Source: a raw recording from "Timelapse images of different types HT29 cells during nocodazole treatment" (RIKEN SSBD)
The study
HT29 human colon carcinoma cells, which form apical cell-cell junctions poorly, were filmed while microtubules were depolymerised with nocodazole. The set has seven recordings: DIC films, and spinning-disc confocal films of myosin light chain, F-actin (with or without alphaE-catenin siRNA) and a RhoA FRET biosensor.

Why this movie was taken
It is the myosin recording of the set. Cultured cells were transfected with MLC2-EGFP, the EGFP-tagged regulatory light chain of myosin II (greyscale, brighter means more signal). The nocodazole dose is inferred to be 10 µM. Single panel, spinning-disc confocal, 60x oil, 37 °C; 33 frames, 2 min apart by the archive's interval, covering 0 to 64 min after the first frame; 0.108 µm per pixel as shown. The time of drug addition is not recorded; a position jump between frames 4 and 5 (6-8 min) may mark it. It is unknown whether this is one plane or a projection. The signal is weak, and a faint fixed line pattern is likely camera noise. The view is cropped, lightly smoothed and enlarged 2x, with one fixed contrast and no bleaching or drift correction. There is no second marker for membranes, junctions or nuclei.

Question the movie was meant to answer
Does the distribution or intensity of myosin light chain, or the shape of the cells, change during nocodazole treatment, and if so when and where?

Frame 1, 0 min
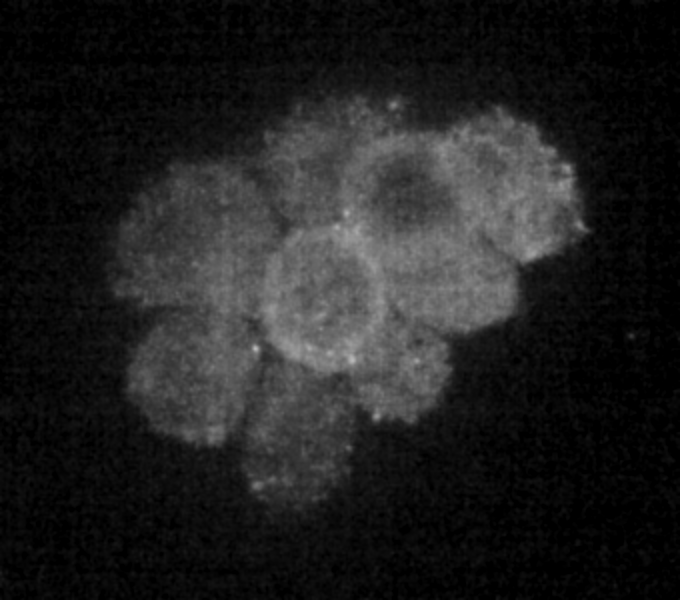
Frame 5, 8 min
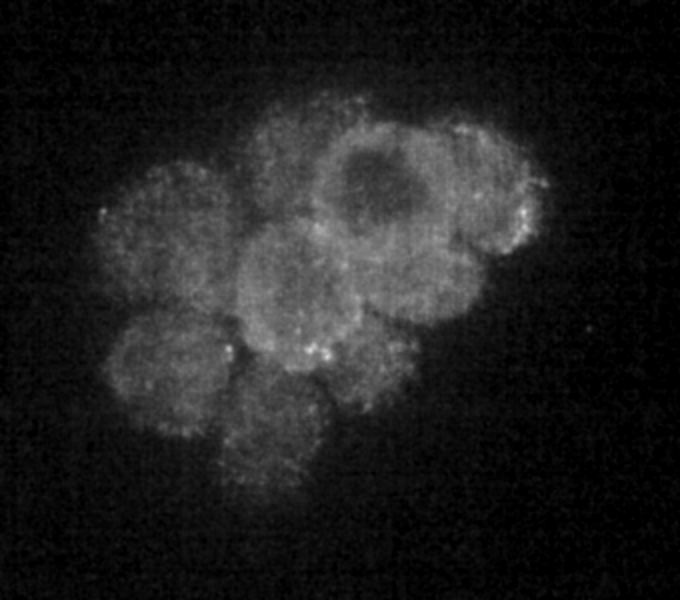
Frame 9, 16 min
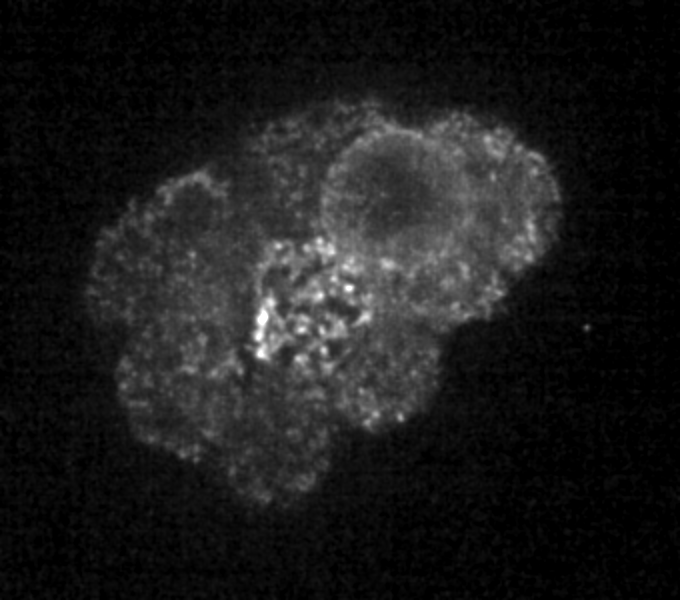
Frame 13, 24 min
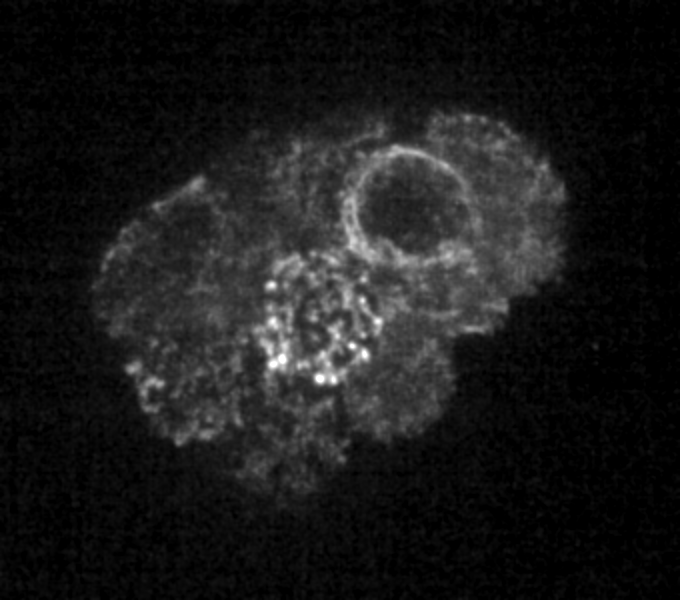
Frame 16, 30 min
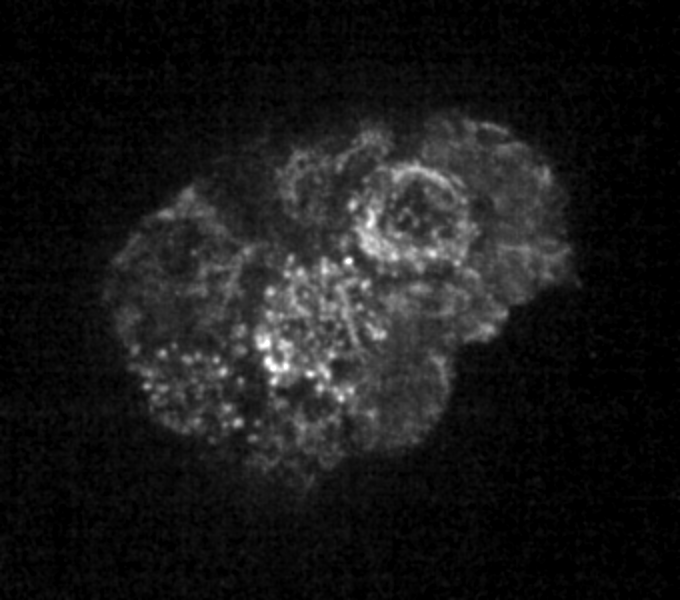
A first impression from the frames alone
Scalloped island smooths within about 6 min, as if the cells compact before they later pull apart. Seen: up to 12 min each cell bulges separately, with dark notches between neighbours. Between 14 and 20 min the notches on the left and lower side fill, cell borders become hard to see, and the island takes a smooth common outline. Dark clefts open inside the island only after about 28-30 min. Established: rising cortical tension together with cadherin adhesion can compact cell groups. Inference: there may be two phases, first an island-wide compaction close to the myosin switch, then separation as cells contract. The first phase is more nearly simultaneous than the myosin patterns of single cells. It matters because HT29 cells form junctions poorly, so transient compaction could be a junction-restoring step even though no myosin belt appears. A change to a lower, more spread focal plane is the main alternative.

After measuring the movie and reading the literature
Colon cancer cell clump partly smooths under nocodazole
In one clump of colon cancer cells given a microtubule-destroying drug, two to four of six measured dents in the outline filled in over a few minutes, which resembles the closing of gaps that the authors already described.

What cannot be tested comes first: there is no z-stack, membrane marker, untreated film or inhibitor, so the cause of the shape change is inferred.

Seen: in one island, the outline becomes modestly less scalloped between about 12 and 20 min. Solidity rises from 0.919 to 0.946 with almost constant area, and the direction holds at 8 of 8 settings. The change is partial. At the main setting 4 of 6 notches at least halve, one barely changes and one deepens; at other settings 2-4 halve, and at the strictest none does. 'Whole island outline' is therefore too wide. The lower-left notch fills 2-6 min before the left one in 6 of 8 settings, but the order fails at the strict threshold. Two interior borders also fade, noisily and one of them only briefly.

Could imaging produce it? Artificial blur can raise solidity as far, but only with edges of 2.5-2.7 um; observed edges stay at 1.44-1.65 um, and the naturally blurred frame 5 shows no rise. Averaging early frames and undoing the display gamma do not produce or remove it. Evidence on the other side is a dim rim that widens outside the outline and a round cell whose ring narrows from frame 10 on. A shift of plane without blur, or thin protrusions filling the notches, remains possible. Whether the film is a projection is unknown.

The label-free DIC film gives partial support. By eye, gaps fill in 6 of 7 groups of touching cells, but only about 3 of 7 become smoother; others become rough with blebs. One measured island rises to 0.93-0.94 and falls back to 0.91; a measured pair does not rise.

Later separation is not established. In none of the six DIC groups that filled did I see gaps reopen. Dark regions in the myosin film may simply lack myosin after networks draw inward (inference). The late fall of solidity in both films speaks the other way, although a rounded cell contributes in DIC.

The source paper already reports gaps disappearing from about 20 min, cortical myosin contraction within 10 min, and RhoA/ROCK dependence of junction rebuilding. Nocodazole compaction was also reported in Colo 205 cells. Only the per-notch timing in one island is left, which is too little to support a new two-phase process. The best account, at about 60%, is the known contraction with contacts held.

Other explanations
1) Focus or cell-height change, about 20% as main cause. Blurring early frames by 0.86 um alone gives solidity 0.940-0.945, so blur can imitate the number; but it needs an edge width of 2.5-2.7 um against 1.44-1.65 um observed in frames 8-13, and the naturally blurred frame 5 (2.27 um) shows no rise. For it: a dim rim outside the outline grows (3-6 um halo 0.07 to 0.093; 20% contour moves out from -0.60 to -0.90 um), and the round cell's ring narrows from 14.7 um (frames 6, 8, 9) to 13.4 um at frame 12 and further later, which contraction or a different plane would both give. A sharp change of plane is not excluded.
2) Blebs or thin protrusions filling notches, about 30% as contributor. Supported by blebbing in DIC and the growing dim rim.
3) Brightness or threshold artefact, about 5%: 8 of 8 settings and a fixed offset agree on direction.
4) Late clefts as true retraction, about 30%; the paper mentions retracting peripheries in Lifeact films, which could not be opened.

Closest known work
Nearest: PMC5705652 (passages opened). Same line and drug, gap closure from about 20 min, myosin contraction within 10 min, RhoA/ROCK dependence. Left as new: only per-notch depth and timing in one MLC2 island.
PMC4742228 (passages opened): nocodazole makes Colo 205 colon carcinoma cells aggregate and compact, blocked by p120 depletion; brightfield at 1.5-2 h, attributed to p120 dephosphorylation.
PMC1444913, PMC6361217 (not opened; openings seen): microtubules in junction disassembly and spheroid formation.

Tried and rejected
Otsu and triangle thresholds follow interior texture late. Without closing, late depths of 6-10 um are leaks into the dark region. Debris-dot drift tracking failed. Ring fit failed in frames 1-5 and 7. DIC outline includes a halo and a rounded bright cell; trend only. Averaging: the mean of frames 1-4 gives 0.921 and the maximum 0.915, so averaging repeats in time does not create the rise; undoing the gamma leaves it (0.915-0.919 to 0.939-0.947). A z-projection cannot be tested. At the 0.45 setting the lower-left notch re-deepens to 3.9 um at 26-32 min, in line with late loss of signal there.

